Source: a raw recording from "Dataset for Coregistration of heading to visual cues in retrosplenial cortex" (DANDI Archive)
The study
The authors head-fix awake mice under a two-photon microscope inside an air-floated circular chamber with visual cues on its wall. A motor turns the chamber and the mouse walks along with the floor, so its heading relative to the cues changes while its head stays still. They ask how retrosplenial cortex aligns the sense of heading with visual landmarks.

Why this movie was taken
It is one of many recordings across mice, cell bodies or incoming axons, and cue or lighting conditions; it was not chosen for its content. Female mouse SKKS090, 'light fade' session; whether the lights were on here is not recorded. One grayscale panel shows GCaMP6s (brighter when a neuron fires) in excitatory cell bodies and neuropil (Slc17a7-Cre). The chamber is still from 0 to 3.8 s, then turns at about 20 degrees/s from 3.9 s to the end at 53.7 s; full turns are completed at 22.3 and 40.5 s. There are 180 frames, 0.3 s apart, each averaging 3 raw frames; pixels are binned to 1.82 µm (field about 690 µm). Lightly smoothed, fixed contrast, no motion or bleaching correction; an excerpt of a longer recording, possibly rotated or mirrored.

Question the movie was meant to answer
Does the fluorescence of individual cells or of the neuropil vary with chamber motion or with the mouse's heading, and if so, how?

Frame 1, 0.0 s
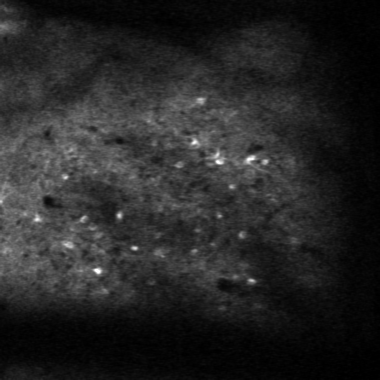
Excitatory neurons of retrosplenial cortex, which receives head-direction signals from the anterior thalamus and landmark information from visual cortex, are being watched as they combine the two. Other work shows that some of these neurons fire preferentially at particular headings. Because the head is fixed, turning the chamber gives the mouse moving cues and its own stepping but no normal vestibular rotation signal, so heading has to be inferred largely from vision and locomotion. Spikes let calcium into the cell, and GCaMP6s reports it within a fraction of a second but fades over a second or more, so brief bursts will look prolonged and slightly late.

The chamber is now still and heading is constant. Roughly two dozen somata stand out from a moderately bright neuropil, the mesh of dendrites and local axons whose glow pools many processes. Several are rings, as expected when the sensor is kept out of the nucleus, and a thin process, probably a dendrite, runs beside one bright pair. Dark gaps are probably blood vessels, which lack sensor and shadow tissue below. Bright cells could be firing or simply rich in indicator, and one frame cannot tell; many quieter neurons probably blend into the neuropil.

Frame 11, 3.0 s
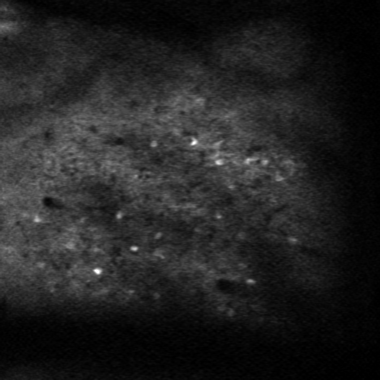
Individual excitatory neurons change their activity while the chamber is still, so a fixed heading does not mean a fixed firing pattern. The ring-shaped soma near the large vessel gap in the left half of the tissue loses more than half its brightness in about 2 s, and a small soma above it is faint by 1.8 s. Such gradual fading fits calcium being cleared, and GCaMP6s releasing it, after bursts that began before the movie. Meanwhile, a round soma, dim at first, is clear from 1.2 s, and a small group beyond the brightest pair lights up by 2.4 s.

Other somata stay bright, including the brightest one in the lower left, so they are either firing steadily or rich in indicator. The neuropil is not flat either: it brightens briefly near 1.2 s, then falls by about a sixth by 3.0 s, perhaps because local input or arousal fluctuates. A slight focus shift could contribute, since the thin process also fades, but the staggered timing argues against one shift explaining everything. This ongoing activity, possibly tied to stepping or arousal, is the baseline for judging rotation.

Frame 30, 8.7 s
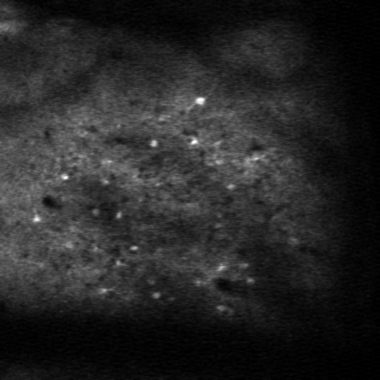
Different excitatory neurons become active as the chamber turns through roughly its first 95 degrees. Within about a second of rotation onset, at 4.8 to 5.1 s, several rise together: the upper-edge soma, one below the lower-right vessel, one in the lower left and one at the right. Neuropil and fine tissue texture change slightly then too, so a response to movement and a small depth shift are both possible. The brightest lower-left soma fades gradually and is nearly lost by 8.7 s; falling activity is likely, though the tissue's appearance also shifts over these seconds.

The small soma above the left dark patch, which had faded at rest, lights again at 5.1 s and stays lit, so the starting heading alone did not sustain it. The upper-edge soma climbs on to become the brightest, with thin processes, probably dendrites, glowing on either side. One soma in the central bright group flares at 6.9 s and is fading by 8.1 s.

Such turnover would fit neurons preferring different headings, yet stepping, arousal or spontaneous activity could also produce it. Recurrence at the same heading on later turns would be stronger evidence.

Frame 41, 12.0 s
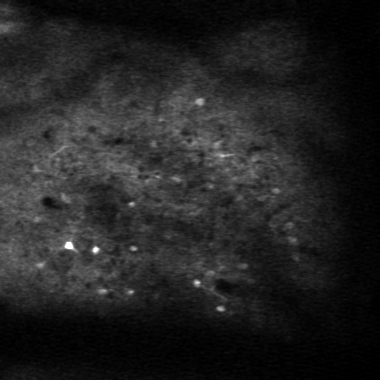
A new set of excitatory neurons takes over as the chamber turns from about 95 to 160 degrees. Two neighbouring lower-left somata rise in sequence: the right one by 9.9 s, the left from 10.2 s to a peak near 11.4 s, when its proximal dendrite also glows. Both stay bright to 12.0 s, probably from sustained firing. Neither is the cell that was brightest at rest, which lies about 50 µm away and is still dim.

A soma below the central dark patch jumps to brightness between 9.0 and 9.6 s and has lost about half of it by 12.0 s, a cell-specific burst. Cells active earlier decline: the upper-edge soma dims, the central flaring soma is almost dark from 9.3 s, and the small one above the left dark patch is nearly gone by 12.0 s.

These changes ride on a tissue-wide one. The neuropil brightens everywhere by about a tenth at 9.0 s, several somata along the lower tissue brighten with it, and fine structure, including a branched process at the left, then looks different until it softens by 12.0 s. Shared input or arousal could brighten the neuropil; a small depth shift probably changes the structure. Heading remains one possible driver among several.

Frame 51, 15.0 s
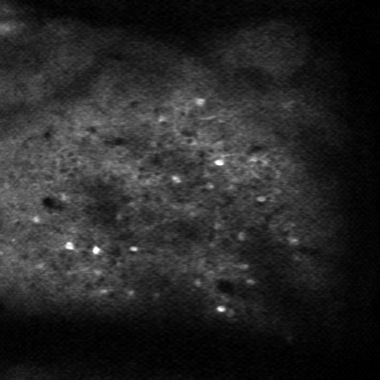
Retrosplenial neurons and the tissue around them dim together and recover as the chamber turns from about 160 to 220 degrees. Neuropil falls to a low near 13.8 s, then brightens by almost a fifth by 15.0 s. The right cell of the lower-left pair and the soma below the lower-right vessel follow the same dip and rebound, and fine structure changes with them. Separate firing bouts would look like this, but a small depth shift or a shared arousal signal is at least as likely. Several other somata, some ring-shaped, emerge in the same second.

Other changes keep their own timing. A soma in the central bright group, the one that flared near 6.9 s, relights at 12.6 s while the neuropil is still low and keeps brightening to about 14.4 s, as repeated firing would produce. The soma right of the lower-left pair also brightens by 12.6 s and holds. The soma left of the lower-right vessel and its attached process, probably a dendrite, fade together, as calcium clearing would predict.

The brightening now resembles the one near 9.0 s, although the heading is more than 100 degrees away, so heading alone need not explain either.

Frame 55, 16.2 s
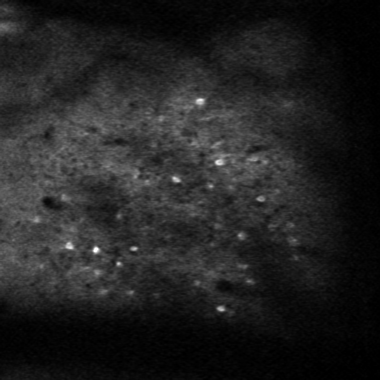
Single retrosplenial excitatory neurons keep switching on and off as the chamber turns only about 25 degrees further, from roughly 215 to 240 degrees. A small soma below and between two bright lower-left cells is barely present at 15.0 s, visible at 15.3 s and near its peak by 15.6 to 15.9 s. That fast rise fits a burst of spikes letting calcium in, and it comes while the neuropil is no longer rising. Over the same second, the soma in the central bright group dims clearly by 15.6 s and has recovered by 16.2 s. The upper-edge soma, which never went dark, strengthens again.

The neuropil falls by about a tenth by 16.2 s and several fine processes weaken with it, ending the brightening that peaked at 15.0 s. Reduced local input could do this, but a small focus shift is as likely. A change of depth can also bring one cell into view while losing its neighbour, so the central soma's brief dip is weaker evidence of firing than the small soma's burst. Heading tuning remains untested until the second turn passes these angles.

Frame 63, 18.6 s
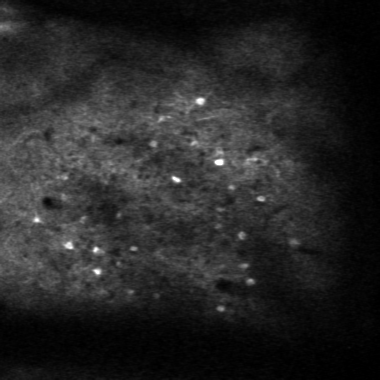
Neighbouring retrosplenial excitatory neurons hand activity over at different times as the chamber turns from about 240 to 290 degrees. The small lower-left soma that fired near 15.6 s fades through 17.4 s and is faint by 18.6 s, as expected when calcium clears after a short burst. A cell roughly 40 µm away, directly below the right member of the bright pair, climbs from faint at 16.2 s to bright by 17.1 s and stays up, so it probably keeps firing. This is the cell that was brightest at rest, now active at a very different heading. The neuropil is nearly level from 16.2 to 18.0 s, so this handover suggests cell-specific drive rather than a shared local signal.

The far-left soma brightens by 17.7 s along with a thin process, probably its dendrite, and a rounder soma left of the central group emerges at about the same time. The soma below the lower-right vessel declines. At 18.6 s neuropil, fine processes and several somata begin to brighten together; shared activity or a focus shift could explain that. This first pass still cannot separate heading from stepping or arousal.

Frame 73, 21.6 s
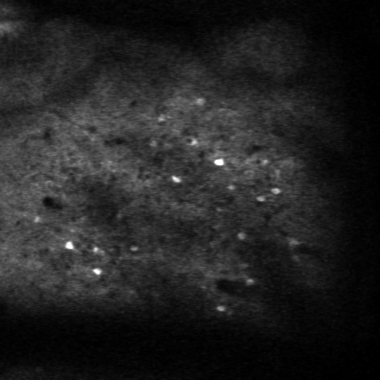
Two close retrosplenial excitatory neurons fire in succession as the chamber turns from about 290 to 345 degrees, nearly completing its first revolution. The soma right of the central group brightens by 19.2 s. A second, about 30 µm away and nearly dark a moment before, appears at 19.5 s, peaks near 20.1 s, then slowly fades, as a brief burst followed by calcium clearance and sensor decay would do. That offset could reflect neighbouring preferred headings, but one pass cannot show it.

The neuropil brightens by about a tenth around 18.9 to 19.2 s and then falls by a sixth by 21.6 s, the third such swing since rotation began. Many somata follow it: the one below the lower-right vessel flares at 19.2 to 19.5 s and fine processes beside the central and upper-edge somata come and go. Shared input, arousal or a small depth shift could cause this. The second cell of the close pair jumps just as the neuropil begins to fall, so its burst is more clearly its own.

The upper-edge soma dims steadily and the far-left soma fades over the following seconds. Two bright somata dip near 19.8 s and recover, probably with the shift.

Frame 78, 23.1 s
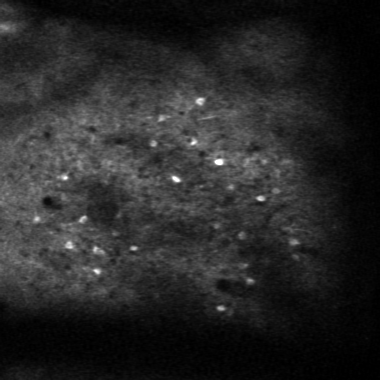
Retrosplenial excitatory neurons switch on in a cluster as the chamber completes its first turn and the starting heading returns at 22.3 s. A soma beside the large dark patch on the left emerges at 21.9 s and is clear by 22.2 s, when a smaller one above it appears; both stay lit, as renewed firing would produce. They are the two somata that were fading at rest, so both have now been active near the starting heading twice. That is a first hint of recurrence, but the smaller one was also lit through much of the first quarter turn, and one return could be chance.

The upper-edge soma brightens from 22.5 s, another rise at a widely different angle, which argues against a single preferred heading. The left member of the close pair right of centre brightens while its neighbour fades, and the left cell of the lower-left pair also dims.

The neuropil rises by about a tenth from 21.6 to 23.1 s and fine processes sharpen around 22.5 s, so shared activity or a small focus shift may add to some of the rises. The left soma's emergence precedes most of that brightening. Similar swings came at other headings, so the neuropil gives no specific response to the completed turn.

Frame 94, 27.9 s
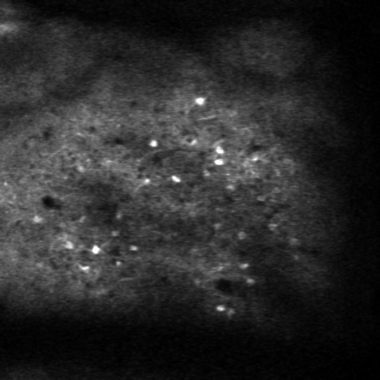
Retrosplenial neurons brighten in a group and fade again, twice, as the second revolution passes from about 15 to 110 degrees. At 23.4 to 24.0 s the neuropil peaks, both cells of the lower-left pair flare and many other somata rise with them; at 27.6 to 27.9 s it happens again. With those near 9.0, 15.0 and 19.2 s, these group swings have come every 4 to 6 s, roughly once per quarter turn. They could be activity shared across the population, stepping or arousal, or the tissue shifting slightly in depth as the chamber turns. The right pair cell's rebound at 27.9 s, near its first-turn angle, therefore says little about heading.

Changes off this rhythm are more informative. Two somata, one just above the bright cell right of centre and one left of centre, jump from faint to bright at 25.5 to 25.8 s while the neuropil barely moves, as bursts of spikes would produce; neither was conspicuous on the first turn. A soma near the upper centre climbs more slowly.

The two left-sided somata lit at the turn fade, the smaller becoming faint by 25.8 s and the other dim by 27.9 s. A soma below the lower-left pair emerges at 27.6 s. The upper-edge soma stays bright throughout.

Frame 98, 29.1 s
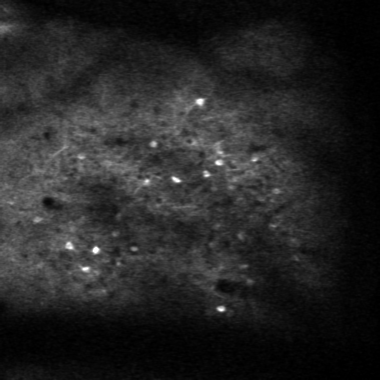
The lower-left pair of retrosplenial excitatory neurons repeats its first-turn order as the second turn passes from about 110 to 135 degrees: with the right cell already bright, the left climbs modestly from 28.2 to 28.8 s. On the first turn the left cell began rising at roughly 125 degrees, so this could be heading-related recurrence. But it was already moderately bright here, both cells also flared near 35 degrees, and both now change with the rest of the tissue, so the match is weak.

Right of centre, the upper soma that rose at 25.5 s fades to about half by 28.5 s, while a soma about 50 µm below and to its left brightens by 28.5 s and holds; the bright cell between them dims only slightly. The soma below the lower-left pair also stays bright. The fade is quick, so a small focus shift probably adds to falling activity.

The thin process at the left, seen near this heading before, also sharpens. If the tissue shifts with chamber angle, some recurrence is mechanical. The neuropil falls by about a tenth from its peak at 27.9 s, as after the earlier group brightenings.

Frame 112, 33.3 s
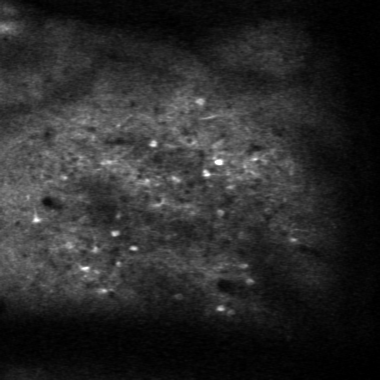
Individual retrosplenial excitatory neurons change on their own schedule before another group brightening, as the second revolution passes from about 135 to 220 degrees. A round soma above and right of the lower-left pair climbs from faint at 29.4 s to bright by 33.0 s through ups and downs of the neuropil, as repeated firing would produce; nothing comparable appeared there on the first turn. The soma just right of the lower-left pair brightens by about 30 s and holds, near the 170 degrees at which the same cell rose on the first turn. It is never dark and rises at other angles too, so this is only a hint of recurrence.

At 33.3 s neuropil, fine processes and many somata brighten together. The soma below the lower-right vessel fades through 32.4 s and rebounds then, again near 220 degrees, as do several others that emerged at 15.0 s. Heading-related input could produce this, but such group rises also came near other quarter turns.

The lower-left pair and a central soma fade by 31.2 s while the cell right of centre becomes the brightest. A depth shift can also produce opposite changes. The far-left soma brightens well before its first-turn angle of about 270 degrees.

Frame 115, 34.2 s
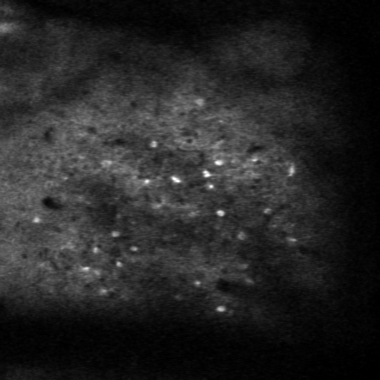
Several retrosplenial excitatory neurons brighten almost together as the second turn passes from about 220 to 235 degrees. Between 33.0 and 33.6 s a round soma below the central group goes from nearly dark to bright, a cell not conspicuous earlier; the central soma and its left neighbour rise with it, and they hold or slip slightly through 34.2 s. A curved profile at the right edge of the active tissue also switches on by 33.9 s. A small soma just below the persistent bright one climbs more gradually, as calcium building up over repeated spikes would do.

The cell that was brightest dims, as do the far-left soma and its process, while the neuropil falls back by about a tenth from its peak at 33.3 s. A depth shift could bring some cells into focus and lose others, and this is another of the group brightenings that return about once per quarter turn, so joint timing alone does not show joint firing. The round soma's rise is too large to follow from the neuropil change alone.

The small lower-left soma that fired here on the first turn also strengthens: possible heading-related recurrence, but it has risen at other angles with the group as well.

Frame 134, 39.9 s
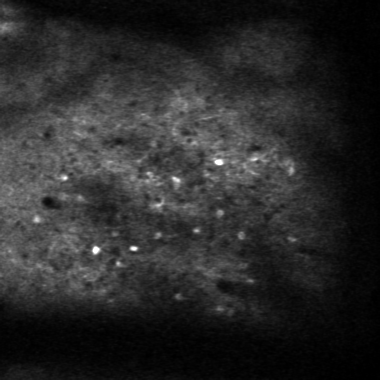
Retrosplenial excitatory neurons replace one another again as the second turn passes from about 235 to 350 degrees. Several of the cluster that had just brightened fade at different times: the central soma's left neighbour by 35.1 s, two to its right by 38.4 s. Two somata below the centre, barely visible at 35.1 s, are clear by 38.1 s and persist, probably firing repeatedly. Meanwhile, the upper-edge soma and the left cell of the lower-left pair, bright for most of the movie so far, become faint; their firing may have stopped, or they may be drifting out of the imaging plane.

The right cell of the lower-left pair flares at 36.6 and 39.9 s, each time as neuropil and fine texture brighten across the tissue. These could be bouts, but they follow the shared rhythm too closely to count as independent.

The small soma above the left dark patch, active at rest and near 350 degrees on the first turn, relights from 38.7 s, near 325 degrees and before the last group brightening: a stronger hint of recurrence near the starting heading. Its partner beside the patch stays dark; the faint soma emerging at 39.9 s lies almost 40 µm away from it. So the pair as a whole does not repeat.

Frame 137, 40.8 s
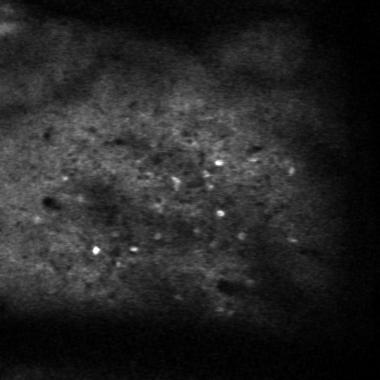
One retrosplenial excitatory neuron right of centre fires strongly as the second turn ends, from about 350 degrees through the starting heading to about 5 degrees. Its ring-shaped soma nearly doubles in brightness from 39.9 to 40.8 s, as calcium would while building up over repeated spikes. The neuropil falls by about a tenth over the same second, so this rise is the cell's own. Two small somata about 25 µm apart, below the bright upper cell, also emerge in sequence, one at 40.2 s and the other by 40.5 to 40.8 s. Two somata about 55 µm from the climbing cell dim, one of them to half its brightness, as falling calcium would predict.

The small soma above the left dark patch dims steadily and is weaker by 40.8 s, whereas on the first turn it stayed lit past the starting heading. Its bouts therefore only partly overlap in angle, and the recurrence looks weaker.

Neuropil and fine processes dim together after their peak at 39.9 s, so a small focus shift may exaggerate the fades. That peak came just before the turn was completed, but similar ones came at other angles, so it is not specific to the starting heading.

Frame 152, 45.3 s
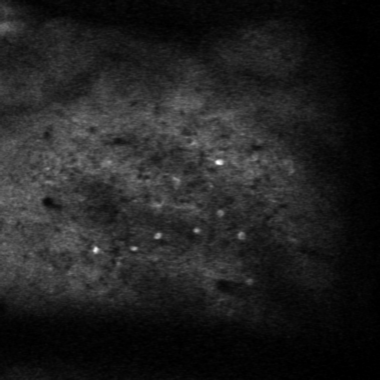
Two retrosplenial excitatory neurons right of centre, about 55 µm apart, swap activity as the third turn passes from about 5 to 95 degrees. The cell that climbed as the last turn ended declines from 41.4 s to about half its peak by 43.2 s, a slow fall that suggests firing tailing off, though it stays visible and recovers slightly at 44.1 s. Its neighbour, which had been fading then, brightens from 43.8 s, is strong by 44.4 s and weakens again by 45.3 s. Two somata below the centre also rise by 41.4 to 41.7 s and persist, and the small pair beneath the persistently bright upper cell fades.

A tissue-wide change probably shapes some of this. The right cell of the lower-left pair dims through 43.2 s and rebounds at 44.4 s, as neuropil brightens, the branched central soma and fine texture sharpen and several neighbours weaken. I therefore would not count that rebound as a firm new bout. This cell also dims through 35 degrees, where the pair flared last turn, and its left partner stays dark, so that recurrence fails. The neuropil brightens near 44.1 s and is lower by about a tenth at the end.

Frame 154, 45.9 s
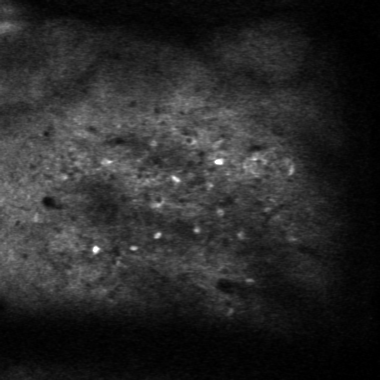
The whole tissue brightens at this step, from about 95 to 105 degrees on the third turn, so few of these somatic rises can be read as separate firing. The neuropil gains about a fifth within 0.6 s, more than in most earlier swings. By 45.9 s an elongated central soma, a soma left of centre and curved structures near the right edge of the active tissue all stand out together, while dark, nucleus-sized gaps and fine texture sharpen around them. Broad input or arousal could raise calcium everywhere; the altered fine structure suggests that a small depth shift also contributes. The central soma, which had already begun to brighten at 45.6 s, may be firing as well.

The tissue brightened near this angle on both earlier turns. That could reflect heading-related input or movement locked to chamber angle, but similar brightenings near other quarter turns mean it is not a response to this heading alone.

The lower-right soma of the pair that had just swapped activity dims by 45.6 s, before the sharpening, and does not recover; its bout is probably ending. The bright upper soma stays strong, suggesting continued firing.

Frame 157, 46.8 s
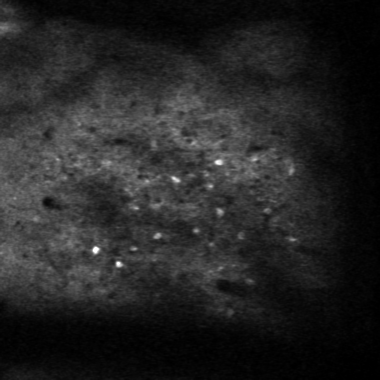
One lower-left excitatory neuron starts a clear burst as the third turn passes from about 105 to 125 degrees. Its soma is barely visible at 45.9 s, emerges at 46.2 s, is bright by 46.5 s and holds, as fast calcium entry followed by slow sensor decay would produce. Its bright neighbour about 50 µm away, the right cell of the lower-left pair, stays fairly steady and the neuropil falls by about a tenth, so a focus shift alone is an unlikely cause.

The bursting cell is the small one that fired near 230 degrees on the first turn and strengthened there on the second. It has also been moderately bright at several other angles, so this strongest burst, near 110 degrees, argues against a single preferred heading.

The soma left of centre fades after 46.2 s, and the central ring and right-edge structures soften by 46.8 s, as the group brightening ends and the tissue's fine structure changes back. The elongated central soma persists, making continued firing there more likely.

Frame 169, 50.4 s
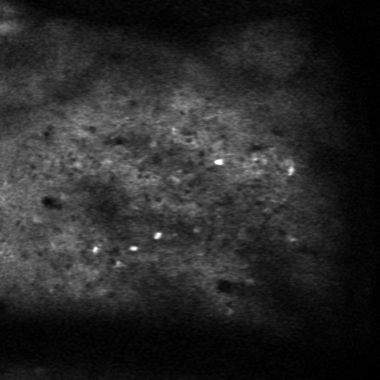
Retrosplenial excitatory neurons hand activity from one lower-left group to its neighbours as the third turn passes from about 125 to 195 degrees. Two somata about 50 µm apart fade over roughly two to three seconds, the one that had just burst becoming faint by 49.2 s, so its burst was brief. Meanwhile, the two somata to their right brighten progressively from 47.4 s and hold. The left of these is the cell that rose near 170 degrees on both earlier turns. This time its rise starts earlier, near 140 degrees, and it also brightens at other angles, so it gives only a modest hint of heading-related recurrence. The right one was nearly dark at this heading on the first turn, so it does not recur.

The elongated central soma decays, as the same cell did near this angle last turn though not on the first, and several dimmer cells below and right of it fade. The upper soma right of centre stays strong, and the curved right-edge structure brightens. At 50.4 s the faded pair partly rebounds as neuropil rises by about a tenth and fine processes sharpen, another tissue-wide brightening, so refocusing or shared input may explain that return.

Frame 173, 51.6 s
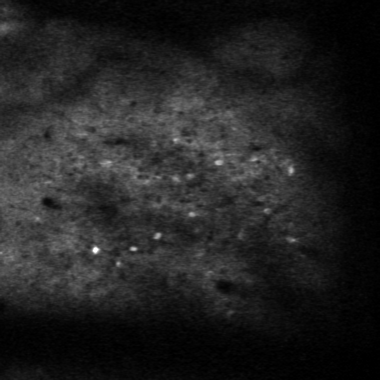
Several retrosplenial excitatory neurons become visible in sequence as the third turn passes from about 195 to 220 degrees, while cells active just before decline. A ring-shaped soma on the right appears at 50.7 s and holds, one below the centre climbs between 51.0 and 51.3 s, and another in the central band is clear by 51.3 s. Somata also emerged together near 220 degrees on both earlier turns, and the ring-shaped soma was briefly visible at this angle on the second, so heading-related input is possible. But group rises have followed nearly every quarter turn, this one began nearer 195 degrees with the neuropil, and the ring-shaped soma also showed near 120 degrees this turn. A tissue-wide state or an angle-locked focus shift fits at least as well.

The upper soma right of centre dims to about 60 percent of its brightness, and the two somata to the right of the lower-left pair weaken, as falling calcium would predict. The right cell of the pair keeps brightening to become the brightest by 51.3 s, even as fine processes soften, so some renewed firing is likely. The neuropil falls by about a seventh from its peak at 50.4 s.

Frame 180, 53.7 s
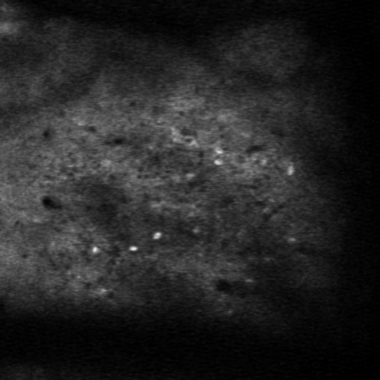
Retrosplenial excitatory neurons end the movie still exchanging activity, as the third turn reaches about 220 to 260 degrees. The soma below the centre fades steadily and is nearly gone by 53.4 s, as expected when calcium clears after a short bout. The small lower-left soma is faint by 52.8 s, near 245 degrees; it peaked near 230 degrees on the first turn, so the bouts overlap only partly. The brightest lower-left soma also dims.

Right of centre, the upper soma dips at 52.2 s and recovers by 53.1 s, while one about 20 µm above it emerges and is distinct by 53.4 s. That is the cell that burst near 65 to 130 degrees on the second turn, so its two bouts fall at very different headings. The two somata right of the lower-left pair stay bright, the left one strengthening by 52.2 s, so their earlier decline was brief. Processes sharpen around a dark, nucleus-sized gap, so refocusing may contribute to the late rises.

Across the movie, individual neurons vary strongly, but no cell recurs convincingly by heading. The neuropil pulses by a tenth to a fifth about once per quarter turn, together with fine tissue structure; shared activity, stepping, arousal and angle-locked tissue movement remain rivals.

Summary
Retrosplenial excitatory neurons are thought to combine head-direction input from the thalamus with visual landmarks. In this movie two kinds of change overlap. First, single neurons fire in staggered bouts. Turnover was already under way while the chamber was still (0 to 3.8 s), and on the first turn (3.9 to 22.3 s) different cells took over every few seconds. Rises often took under a second and fades about two, slower than the roughly half-second half-decay measured in other GCaMP6s mice (PMC4177405), so firing probably tailed off. Second, from about 9 s, neuropil across the tissue brightened by a tenth to a fifth every 3 to 6 s, most often about 4.5 s, or roughly a quarter turn (near 9, 15, 19, 23.5, 28, 33, 36, 40, 46 and 50 s). Many somata rose with it, and fine structure changed about 0.3 s later.

On the second turn (to 40.5 s) and the third, few cells repeated their earlier angles. The lower-left cell brightest at 0.0 s is separate from the lower-left pair; it fired again at 16.5 to 25 s, at very different headings. Fewer somata were bright by 45.3 to 53.7 s.

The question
Partly answered. Individual neurons vary strongly, but rotation is not required (0 to 3.0 s). Several cells rose together within about a second of rotation onset (4.8 to 5.1 s), a possible motion response seen only once. Heading tuning is not shown. Across about 60 bright somata, activity one full turn apart was no more alike than at neighbouring lags once the shared tissue change was removed. The soma right of the lower-left pair rose near 170, 165 and 140 degrees on the three turns, but also elsewhere. The groups emerging near 220 degrees belong to swings that also came at other quarter turns.

Similarity followed elapsed time more than heading: 16.2 and 29.1 s, over 100 degrees apart, share many bright cells, as do 45.3 and 53.7 s, whereas 16.2 and 53.7 s, near 240 and 260 degrees, share few. The neuropil does vary, by the quarter-turn pulses, but with no repeatable once-per-turn pattern. Stepping and arousal remain untested.

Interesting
1. The quarter-turn pulses. They could be shared activity, stepping or arousal, or tissue moving with the chamber. The neuropil's rise and the altered structure are sure, the link to angle moderate (only eleven quarter turns, at one speed), and the cause open. A recording from the same mouse shows structure changing twice per turn instead, which favours movement over a fixed response to the cues. Test with different speeds and directions, depth tracking, pupil and running records.

2. Active cells became fewer by the third turn. The upper-edge soma and the one below the lower-right vessel are bright at 16.2 and 29.1 s but dark or faint at 45.3 and 53.7 s. This could mean adaptation, falling arousal or slow depth drift; fine tissue structure drifts steadily, while a maintained neuropil level argues against bleaching alone. The decline is fairly sure, its cause is not.

3. Some changes ignore the pulses and are the best evidence for cell-specific firing: the handover between cells 40 µm apart at 16.2 to 18.6 s, a jump at 19.5 s right of centre, another just above the bright upper soma at 25.5 to 25.8 s, and the rise at 39.9 to 40.8 s. The bright upper soma itself went nearly dark from 9.3 to 12 s, so it is not simply rich in indicator. Cell-specific input or local inhibition could produce handovers; opposite changes during pulses cannot be used, because a depth shift brightens some cells and loses others. Test with tuning curves over many turns and by silencing nearby interneurons.

